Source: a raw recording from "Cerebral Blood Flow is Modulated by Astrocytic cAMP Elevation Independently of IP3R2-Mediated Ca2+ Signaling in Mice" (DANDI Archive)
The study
Astrocytes wrap the brain's blood vessels. The authors ask whether raising astrocyte cAMP with bPAC, a light-driven enzyme, changes vessel diameter, and whether this needs calcium release through IP3R2. Controls, IP3R2 knockouts, startle and whisker stimulation serve as comparisons.

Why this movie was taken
It is one of many recordings, from the control group for the bPAC mice. Awake female, 12 weeks; the metadata list the Itpr2 (IP3R2) mutant strain, but this animal's genotype and what, if anything, its astrocytes express are not clear. Somatosensory cortex from above, one-photon macroscope. Albumin-mScarlet labels plasma, so surface vessels are bright. Left: fluorescence. Right: smoothed change from the first 14 s (grey none, white brighter, black dimmer, ±5%). Bright lines along both walls mean widening, dark lines narrowing; one of each means movement. Clip 0 to 89.4 s, 150 frames, 0.6 s apart, each averaging three raw frames. Blue light 14.2 to 15.2 s; its leak into the camera can dim all vessels during the pulse. Sideways shifts and broad brightness changes were corrected. It is an excerpt (raw frames 255-704 of 1600); scale not recorded; possibly uneventful.

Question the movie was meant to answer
Does the blue-light pulse change surface vessel width in a control mouse, and if so, when and where?

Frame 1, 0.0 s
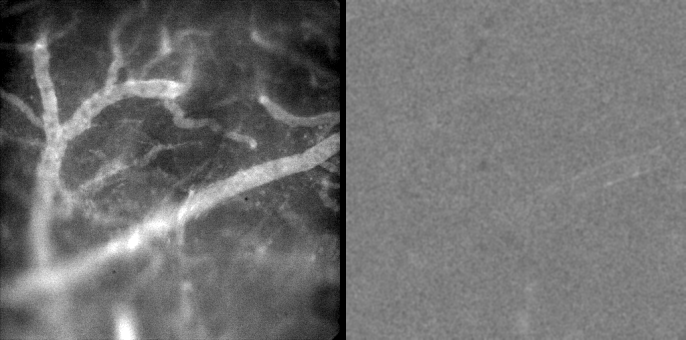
Surface vessels of the somatosensory cortex carry plasma labelled by albumin-mScarlet, so the bright channels report the blood-filled lumen rather than the vessel wall or the astrocytes. Two large vessels dominate: a branched trunk collecting or feeding several side branches, and a long, smooth, oblique vessel that comes close to it lower down. Shape alone does not settle which is arterial.

In pial arteries generally, rings of smooth muscle set the diameter. In awake mice they relax and contract spontaneously over seconds and also respond to neural activity and arousal, while veins change less and more slowly. Astrocyte endfeet surround vessels that penetrate the cortex and may release signals that alter this muscle tone. In bPAC-expressing astrocytes, blue light would raise cAMP; this control asks whether light alone, or handling and arousal, moves the walls. What this animal's astrocytes express is unknown.

The system is at rest, about 14 s before the pulse. Nearly all vessels match their own baseline average, but faint bright lines follow both walls of the oblique vessel's upper stretch, so that segment is probably very slightly wider than its mean. This fits spontaneous tone fluctuation, and makes the vessel the leading arterial candidate.

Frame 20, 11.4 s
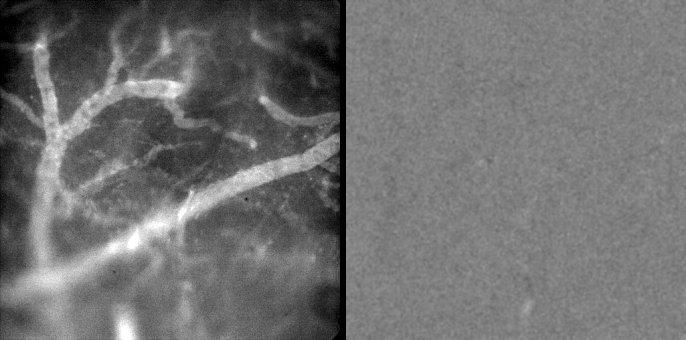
The surface vessels hold a steady diameter through the last seconds before the light pulse, so smooth-muscle tone is not drifting measurably. The faint paired wall lines on the oblique vessel are gone by 1.8 s and do not return as a pair. That is too brief and weak to count as dilation, so my earlier use of them to favour an arterial identity was premature.

What does fluctuate is the plasma signal inside a few vessels. The branched trunk dims slightly across its width at 1.8 s without paired wall lines, then recovers. A small blurred vessel below the oblique one brightens at 1.8 s, dims by 3.6 s and is weakly bright again now. Because albumin-mScarlet fills only plasma, passing changes in red-cell content could do this, but small focus shifts in an awake mouse are equally plausible. A light response must exceed this flicker and persist along both walls.

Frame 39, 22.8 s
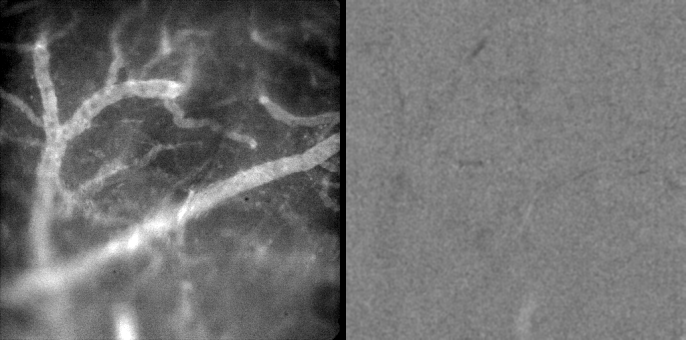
The oblique vessel may widen very slightly just after the blue-light pulse, then settles back. Patchy bright lines appear along its lower wall at 15.6 s and along both walls at 16.2 s, about 1 s after the light ends, when it measures roughly 3% wider than baseline; they are fading by 16.8 to 17.4 s and it is back to width by 18.0 s. Its width already wandered by 1 to 2% before the pulse, so a brief muscle relaxation is possible but barely exceeds flicker. In awake control mice elsewhere, a longer blue light on the cortex dilated arterioles, probably because the animals saw it and startled (PMC10487464).

The branched trunk keeps its width. At 14.4 to 15.0 s the plasma signal drops across whole lumens, with no lasting wall lines, then recovers, as expected of pulse light leaking into the camera.

The small vessel below the oblique one had already brightened by 13.2 s, so the pulse did not start that; it fades, then returns weakly. A short stretch near the trunk's fine upper branches darkens from 12.0 s, also before the pulse, and deepens by 18.0 s, perhaps from more red cells displacing plasma, slight local narrowing, or focus.

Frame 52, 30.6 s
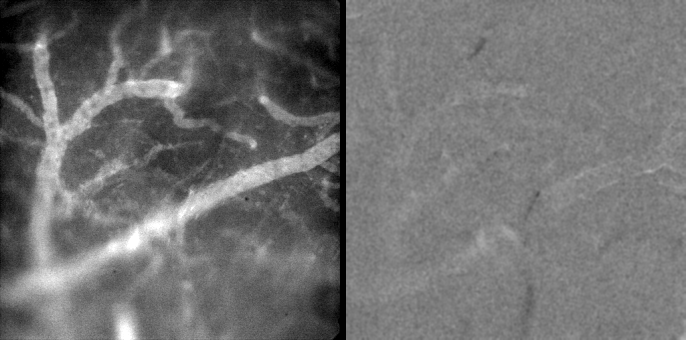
The oblique vessel may be starting to widen slightly: at 30.6 s faint bright lines follow both walls of its upper stretch, about 15 s after the pulse. Earlier traces there were patchy, and the lumen and part of the branched trunk brighten too, just after the trunk dimmed at 29.4 s. A plasma-signal or focus fluctuation therefore remains possible, and only persistence would point to muscle relaxation.

The clearer changes are in small vessels. The vessel below the oblique one brightens at 28.2 to 29.4 s, then turns darker than baseline, along with a thin streak where it meets or crosses the large vessel. Such matched changes make passing red-cell and plasma content more likely than focus alone. Fine vessels between the two large ones brighten locally from 25.2 s and fade by 30.6 s, perhaps from plasma-rich gaps. Near the trunk's upper branches, the short dark stretch persists while its neighbours stay steady, favouring local red-cell accumulation or narrowing over general defocus.

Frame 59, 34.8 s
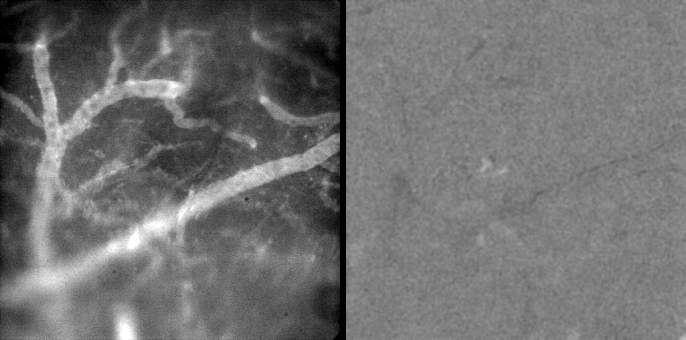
The oblique vessel does not go on to dilate: the paired wall lines of 30.6 s are already breaking up by 31.2 s and are gone by 32.4 s. A fainter pair flickers back at 33.0 s, when the vessel is under 2% wide of baseline, so its tone may be wavering by a percent or two every few seconds. By 34.2 to 34.8 s a thin dark line follows mainly its upper wall, with no clear partner on the lower one, so a tiny displacement or focus change is more likely than muscle contraction. Nearly 20 s after the pulse, neither large vessel shows a sustained width response. The trunk's lumen brightens at 31.2 to 31.8 s and is back near baseline by 32.4 s, again plasma signal or focus rather than calibre.

The steadiest change is in the fine vessels between the two large ones, where small spots stay bright from 31.8 to 34.8 s. Plasma-rich stretches with few red cells would probably do this, as when capillary flow briefly slows, but flow is not resolved here. I called the dark stretch near the trunk's upper branches persistent; it weakens strongly at 32.4 s and deepens again by 33.6 s, which favours changing red-cell content over fixed narrowing.

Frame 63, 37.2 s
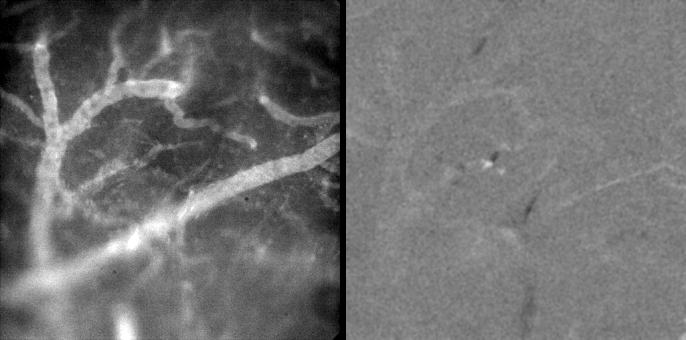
Red-cell and plasma content is probably redistributing more strongly in the small vessels, while neither large vessel shows a clear width change 22 s after the pulse. In the fine vessels between the large ones, the plasma-rich spot seen since 31.8 s brightens in place, and a neighbouring stretch turns dark from 36.6 s. Red cells gathering beside a cell-poor segment would do this, perhaps with slow or stalled flow, though a second dark spot lasts only about a second.

The thin vessel crossing the oblique one darkens at the crossing from 36.6 s, and the small vessel below it is dark from about 35.4 s. If they are continuous, a cell-rich bolus or slight narrowing could link them.

The oblique vessel's dark upper-wall line fades by 36.0 s and a bright line then follows only its lower wall. The trunk's arch also turns from faintly dark to faintly bright, so slight tissue movement or refocusing is likelier than muscle relaxation.

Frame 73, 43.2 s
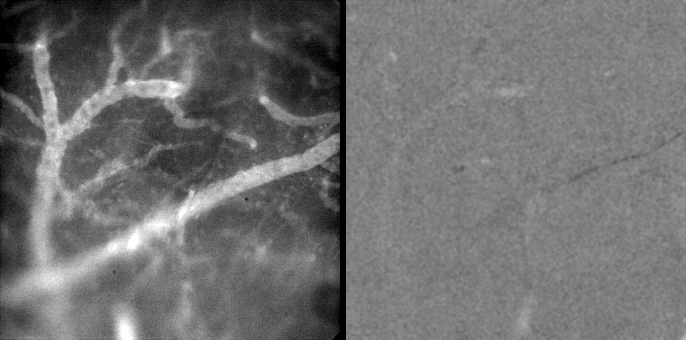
The small vessels refill with plasma, while neither large vessel shows a paired width change 28 s after the pulse. The thin vessel crossing the oblique one loses its dark streak between 39.0 and 41.4 s, and the small vessel below stays dark until 42.0 s. By 43.2 s both are brighter than baseline, which strengthens the idea that they are continuous and that a cell-rich bolus has given way to plasma-rich blood; slight widening could also contribute. The dark stretch near the trunk's upper branches also fades from 42.0 s.

In the fine vessels between the large ones, the bright spot is gone by 38.4 s, then small bright and dark spots alternate. My suggestion of slow or stalled flow could apply only to the earlier spell; passing red-cell and plasma segments fit better now.

The oblique vessel gains a sharper dark line along its upper wall at 43.2 s, without a clear lower-wall partner. Slight displacement is likelier than constriction unless it persists. The trunk's arch brightens only inside its far end.

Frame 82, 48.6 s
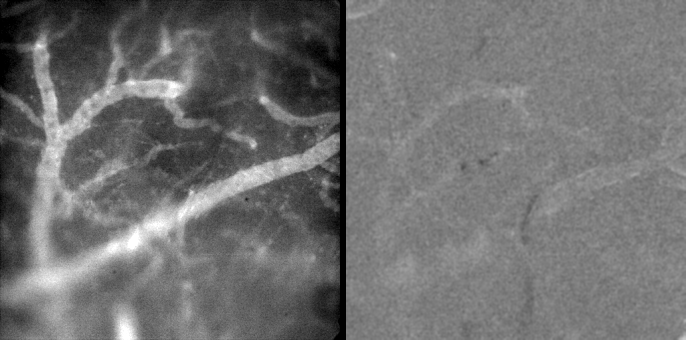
A change shared by several vessels begins at 48.0 to 48.6 s: the trunk's arch, its side branch and the oblique vessel's upper stretch brighten together, with faint lines along parts of both oblique walls, while its blurred lower stretch brightens in broad patches. About 33 s after the pulse, this could be the start of slight arousal-related widening, but a focus shift as the mouse moves would also affect many vessels at once. Only persistence of paired wall lines would favour smooth-muscle relaxation. The oblique vessel's dark upper-wall line of 43.2 s is gone by 44.4 s and returns almost as strongly at 46.2 to 46.8 s, when the vessel measures about 2% narrow, before reversing by 48.0 s. That is a small swing in tone or position, not sustained constriction.

The thin crossing vessel brightens at 44.4 s and fades by 45.0 s, whereas the small vessel below stays bright until 46.8 s. The crossing darkens from 48.0 s, the lower vessel by 48.6 s. This repeated pairing supports continuity, probably with cell-rich blood replacing plasma-rich blood, though narrowing or focus could contribute.

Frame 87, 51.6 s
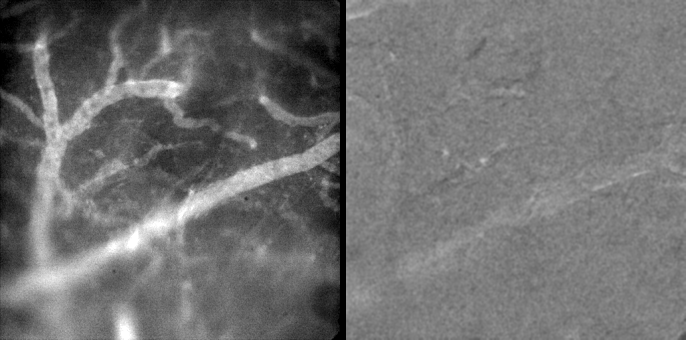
The shared brightening does not develop into vessel widening. The trunk and its arch peak at 49.2 to 49.8 s without lasting paired wall lines, then largely return to baseline by 51.0 s, leaving only the arch's far end bright. A passing focus or plasma-signal change is therefore likelier than arousal-driven relaxation. The oblique vessel differs: a thin bright line stays on its lower wall from 49.2 to 51.6 s. The upper wall shows neither a clear bright partner nor a dark one, so slight one-sided widening cannot be excluded, but tilt or displacement combined with a brighter lumen is more probable.

The small vessels keep exchanging cell-rich for plasma-rich blood. The crossing vessel loses its dark streak by about 50.4 s and the vessel below by 51.6 s, again in that order. In the fine vessels between the large ones, paired dark spots fade by 50.4 s and bright spots appear in the same network. The dark stretch near the trunk's upper branches returns from 49.2 s, then weakens.

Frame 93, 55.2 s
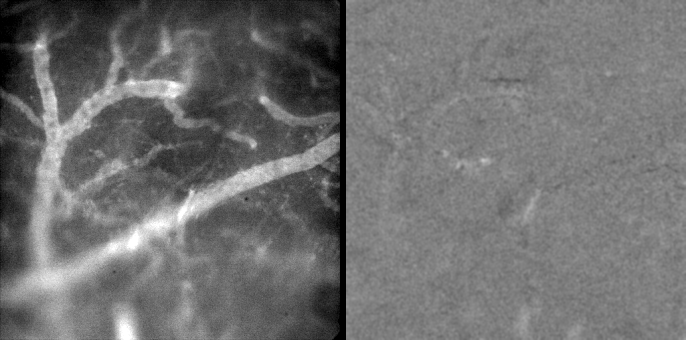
The oblique vessel settles back to its baseline width about 40 s after the pulse: its one-sided lower-wall line fades by 53.4 s and its brighter lumen is nearly normal by 55.2 s. That makes a lasting muscle response still less likely. At the trunk arch's far end, a dark line along the upper wall lies beside a bright strip within the lumen from 52.8 s, a pairing that fits slight displacement better than a calibre change.

The thin crossing vessel fills with plasma-rich blood, brightening briefly at 52.2 s and more steadily from 53.4 s. The small vessel below flips from bright to dark between 52.2 and 52.8 s and is bright again only at 55.2 s. This looser match weakens my claim that one bolus links them.

In the fine vessels, the same cluster of bright spots holds its place from 52.2 s, so slow or stalled plasma-rich segments become plausible again. The dark stretch by the trunk's upper branches eases by 55.2 s without fully regaining its early brightness, so red-cell content probably varies on top of a more lasting change.

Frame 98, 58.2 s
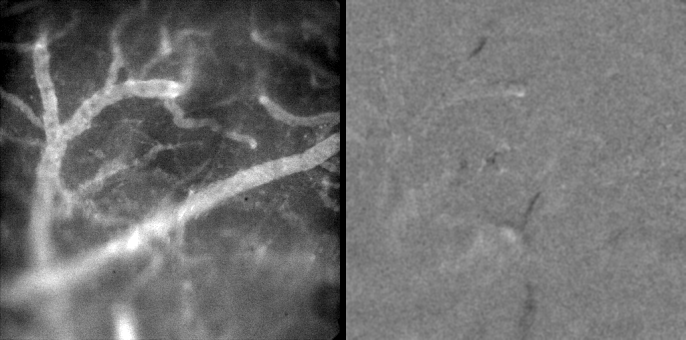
Cell-rich blood is probably replacing plasma-rich blood in several small vessels almost together, while both large vessels keep their width 43 s after the pulse. The short stretch near the trunk's upper branches darkens from 55.8 s. By 56.4 s the thin crossing vessel, the small vessel below it and spots in the fine network have also flipped from bright to dark. The crossing vessel darkens first at its upper end and then down to the oblique vessel, perhaps showing the direction of the cell-rich front. The near-simultaneous change below again allows continuity but does not prove it.

A shared dip or shift in flow could coordinate these separate sites; general defocus explains it less well, since the large vessels do not dim. The fine network's bright cluster is gone by 56.4 s, so any stall was brief.

The oblique vessel's blurred lower stretch brightens broadly, strongest beside the crossing at 58.2 s, without paired wall lines. That suggests plasma signal or focus, not dilation. The arch's dark wall line largely fades, leaving a bright spot at its far end.

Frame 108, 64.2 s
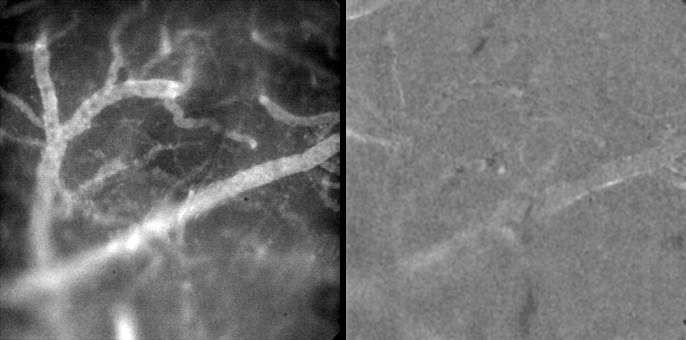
Several vessels begin to change together between 63.6 and 64.2 s, about 49 s after the pulse, which could be the onset of a shared dilation. Two small vessels at the field's edge, one of them joining the trunk from the side, brighten from 63.6 s, and the oblique vessel's lower wall gains a bright line at 64.2 s as one side of the trunk's upper branch also brightens. The oblique vessel then measures only about 2% wide, and its upper wall shows no equally clear bright line but no dark one either, so a small tissue shift cannot be excluded. Its lumen had brightened from 62.4 to 63.0 s. Arousal and locomotion dilate cortical arteries in awake mice, and evoked dilation can begin deeper and spread up to pial arteries (PMC7556878), so small vessels leading a large one would fit. Only a lasting pair of wall lines would show relaxation.

The thin crossing vessel and the small vessel below it both lose most of their darkness by 61.2 s and darken again at 62.4 s, again consistent with continuity. However, the bright patch beside the crossing fades and returns in step, so I leaned too heavily on red-cell fronts: local displacement or focus could produce this bright-dark pairing. The earlier dark upper-wall line, at 59.4 to 60.0 s, was also transient.

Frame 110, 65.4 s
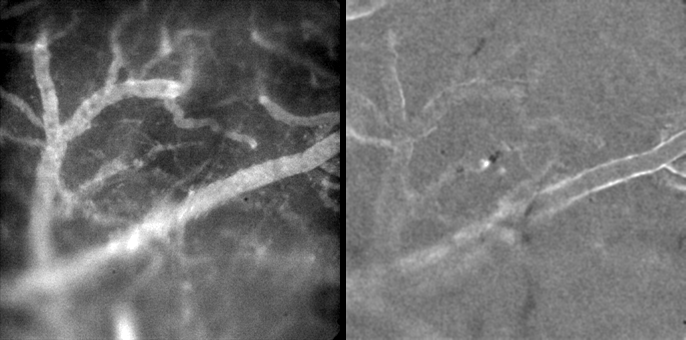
The oblique vessel is now clearly dilating, the first convincing calibre change in this movie. A bright line along its lower wall at 64.2 s gains a partner on the upper wall by 64.8 s, and both are sharp and continuous along its upper stretch by 65.4 s, when the vessel is about 12% wider than baseline. Both walls have moved outward by similar amounts and the lumen brightens far less than they do, so neither displacement nor brighter plasma explains the lines. Its blurred lower stretch widens too, by about 8%.

Smooth muscle relaxing within about a second would do this, which restores the vessel as the leading arterial candidate. A small branch joining it near the field's edge brightens along its walls, and the small edge vessels peak at the same time, so the relaxation is probably shared by several vessels. The trunk widens by only 2 to 3% so far, with fainter, mostly one-sided lines on its upper branch, as expected of a vein.

Starting nearly 50 s after the pulse, this is more likely spontaneous or arousal-related than light-driven. Separately, a spot brightens beside a darkening one in the fine network; local plasma redistribution could do this, or a small vessel pushed aside by the swelling ones.

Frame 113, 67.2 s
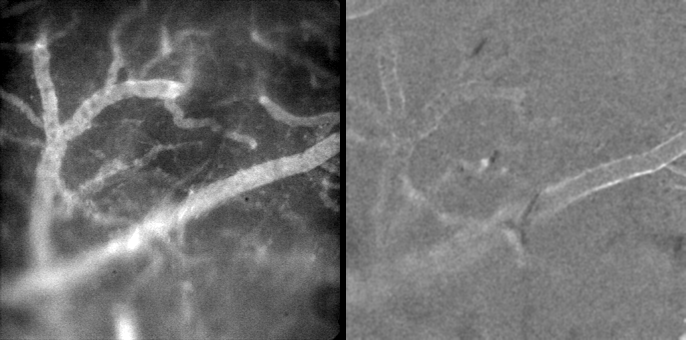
The oblique vessel is still dilated but already easing back, from about 12% at its peak to about 8% wider than baseline at 67.2 s. Its paired wall lines last from 64.8 to 67.2 s around a lumen that brightens far less, then the upper line thins while the lower stays stronger. That persistence supports real smooth-muscle relaxation, with a small displacement probably explaining the late asymmetry. The blurred lower stretch fades but is still about 6% wide, so it shares the dilation, although defocus hides its walls.

The trunk's upper branch carries a line on one wall until 66.6 s, then faint lines on both at 67.2 s, when it is about 3% wider than baseline. If this lasts, the trunk is widening later and less than the oblique vessel, as a vein would when it receives more blood. Its side vessel fades meanwhile, so the quick responders have already passed their peak.

At 67.2 s the thin crossing vessel darkens sharply at the crossing, beside a bright strip just below, so cell-rich blood or local displacement could contribute. The fine network's bright-dark pair weakens but stays in place, compatible with briefly slowed flow or with tissue pushed by the dilated vessels.

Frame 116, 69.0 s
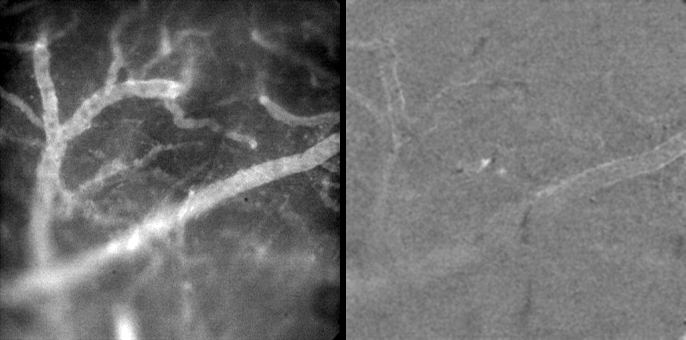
The oblique vessel is returning toward its baseline width, about 54 s after the pulse. Its paired wall lines are still clear at 67.8 s, when it is about 7% wide, thin by 68.4 s, and are faint and patchy by 69.0 s, when 3 to 4% remains. The vessel therefore stayed at least 5% wide for only about 4 s. Smooth muscle briefly relaxing and then regaining tone would explain this, as in spontaneous or arousal-linked fluctuations of pial arteries.

The trunk's upper branch does not follow it down. Its lines vary in strength, but it stays 2 to 3% wider than baseline from 67.2 to 69.0 s. A widening that comes later, is smaller and persists while the oblique vessel recovers fits a vein distending passively as more blood drains into it, although slow focus change could contribute.

The crossing vessel's dark streak fades from its upper end and remains mainly below the oblique vessel, compatible with a cell-rich segment passing downward. In the fine network the bright spot holds its place while its dark partner shrinks, so local plasma enrichment persists; stalled flow remains unproven.

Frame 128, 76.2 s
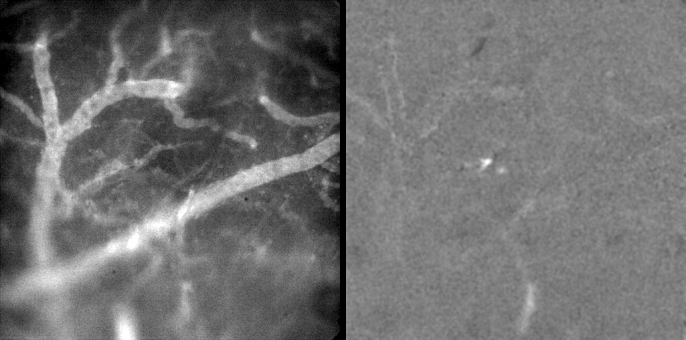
The oblique vessel has regained its baseline width, about 61 s after the pulse. It is still about 2% wide at 70.2 to 72.0 s, with faint lines on both walls at 70.2 s and only the lower wall lined at 71.4 s, and is back to baseline by 72.6 to 74.4 s. The patchy brightening left in the lumen is nearly gone by 76.2 s, without undershoot. Its smooth muscle probably relaxed briefly and then recovered tone.

The trunk behaves differently. Its upper branch stays about 3% wider than baseline throughout, with faint lines on both walls at 70.2 s and again from 73.8 to 76.2 s, and the main trunk stays about 2% wide. This small, slow widening outlasts the oblique vessel's dilation, which fits passive venous filling; venous volume is known to change more slowly than arterial (PMC7556878).

In the fine network the plasma-rich spot stays fixed, now bright for over 10 s, which strengthens the case for a segment with few red cells and slow or stalled flow. The small vessel below the oblique one alternates, then brightens strongly from 75.0 s; a faint trail linking it to the crossing at 76.2 s supports shared plasma-rich blood. The stretch near the trunk's upper branches darkens again, perhaps with red cells.

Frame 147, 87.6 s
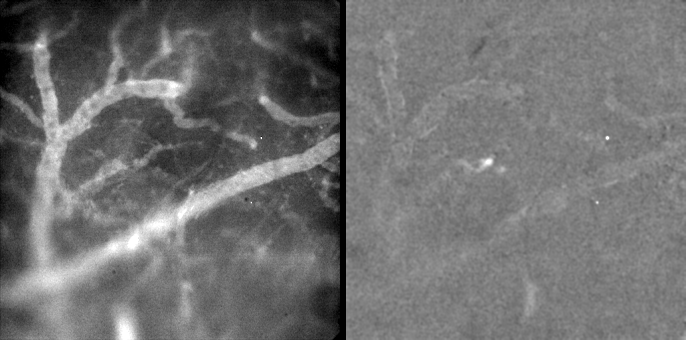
The oblique vessel ends this stretch at resting calibre, 72 s after the pulse, and does not dilate again. Its lumen brightens broadly at 81.6 s, and at 84.0 s a dark upper-wall line sits beside a bright lower one, which fits focus or slight displacement rather than changed muscle tone. The trunk's upper branch remains 2 to 3% wider than baseline, with faint lines often on both walls, so its small, slow widening persists long after the oblique vessel's dilation; no light response is evident.

In the fine network the plasma-rich spot has stayed fixed for over 20 s, and a bright streak extends from it along a fine vessel by 87.6 s. A cell-poor capillary segment with stalled or slow flow is now the best guess.

The small lower vessel fades at 78.0 and 81.6 s and rebrightens each time, probably through changing plasma content or focus. At 84.0 s its trail and the crossing vessel's streak brighten together and converge at the oblique vessel, which supports the two being one vessel passing there, though they could also meet only in projection.

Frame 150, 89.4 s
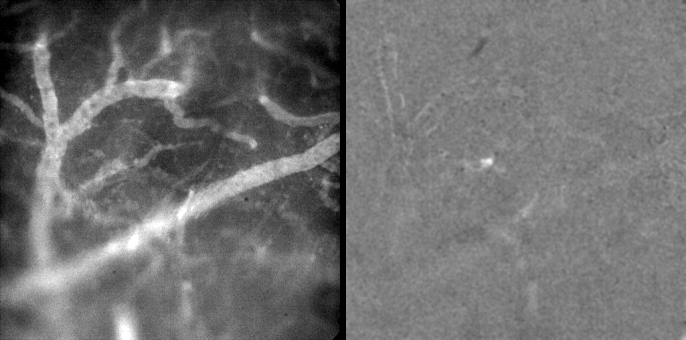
A plasma-rich segment is probably passing between the small lower vessel and the crossing vessel. The lower vessel is bright at 87.6 s, a trail extends up from it at 88.2 s and is nearly continuous by 88.8 s. As the crossing vessel brightens, the lower vessel fades by 89.4 s. This order suggests movement toward the oblique vessel, but over the whole movie the crossing vessel's upper end more often changes first, by about 0.6 s, so the usual direction is probably the opposite and this event alone does not settle it. Focus could contribute.

The oblique vessel's lumen returns to baseline without paired wall lines. The trunk's upper branch carries clearer lines on both walls at 88.8 to 89.4 s, with fainter ones at the arch's base, and is 3 to 4% wider than baseline, so its slow widening has not reversed. Present only since the oblique vessel's dilation, it is not evidently light-driven.

The fine network's plasma-rich spot stays fixed while its streak fades, still compatible with stalled flow. Overall, this excerpt shows no lasting light-evoked width change: at most a marginal 3% widening of the oblique vessel at 16.2 s, then its clear 12% dilation near 65 s and the trunk's small, lasting widening.

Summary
Albumin-mScarlet marks plasma, so this movie reports blood-filled lumens, not astrocytes or smooth muscle. In pial arteries generally, smooth-muscle tone sets calibre and fluctuates with arousal and neural activity, while veins change less and more slowly. Here the oblique vessel stays within about 3% of its resting width from 0 to about 64 s. During the pulse, at 14.4 to 15.0 s, lumens dim without lasting wall lines and soon recover, as expected of light leak. The oblique vessel then dilates: paired wall lines appear at 64.8 s, it is about 12% wider at 65.4 s, still 7% at 67.8 s, 3 to 4% at 69.0 s, and back to baseline by about 73 s. Its blurred lower stretch, a small branch and small vessels at the field's edge change with it. Brief smooth-muscle relaxation is the likeliest cause, which makes this vessel the leading arterial candidate. The trunk widens only 2 to 3%, and its upper branch stays that wide to 89.4 s, as a passively filling vein might. Small vessels repeatedly brighten and darken throughout, probably as plasma-rich and red-cell-rich blood alternate, with focus contributing.

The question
Partly answered. There is no sustained width change after blue light. Faint lines on both walls of the oblique vessel at 16.2 s mark at most a 3% widening, gone by 18.0 s; this has the timing of a startle-like response but barely exceeds the vessel's own 1 to 2% wandering. A similar pair at 30.6 s is gone by 32.4 s. The only convincing dilation runs from 64.8 to about 69 s. Starting about 50 s after the pulse, it is more likely spontaneous or arousal-related, but one trial cannot exclude a delayed light effect. A weak prompt response does not mean that light is without effect in controls: in another recording of this animal, elsewhere on the cortex, an artery widened by about 14% within 3 s of the pulse and by about 22% near 80 s. In awake control mice of a related study, longer blue light dilated arterioles, which its authors attributed to the animals seeing the light (PMC10487464). Penetrating vessels and the roles of genotype and expression remain untested.

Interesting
1. A fine-network spot stays bright in place from about 65 to 89.4 s, and the same region brightened at 34.8 and 55.2 s. A plasma-rich capillary segment with slow or stalled flow could do this; brief capillary stalls occur even in healthy mice (PMC12340613). It brightened just as the oblique vessel dilated, so a small vessel displaced by swelling neighbours is an alternative, though the spot outlasts the dilation. Confidence is moderate for local plasma enrichment and low for a stall. Two-photon line scans would count red cells and measure velocity.

2. The trunk's upper branch widens by about 3% from about 67 s and does not recover by 89.4 s, whereas the oblique vessel peaks within 2 s and recovers within about 8 s. A vein filling passively after an arterial dilation would do this; slow focus drift is the main alternative. Confidence is moderate for the widening and low to moderate for a vein. Flow direction, an arterial-wall label, and repeated width measurements alongside pupil and movement recording would test it.

3. The crossing vessel and the small lower vessel often change brightness nearly together, and the crossing's upper end usually leads by about 0.6 s, although single events differ. They may be one vessel carrying red-cell and plasma segments, or shift focus together. Confidence in continuity is moderate, in flow direction low. A depth stack with fast imaging of labelled red cells would test both.

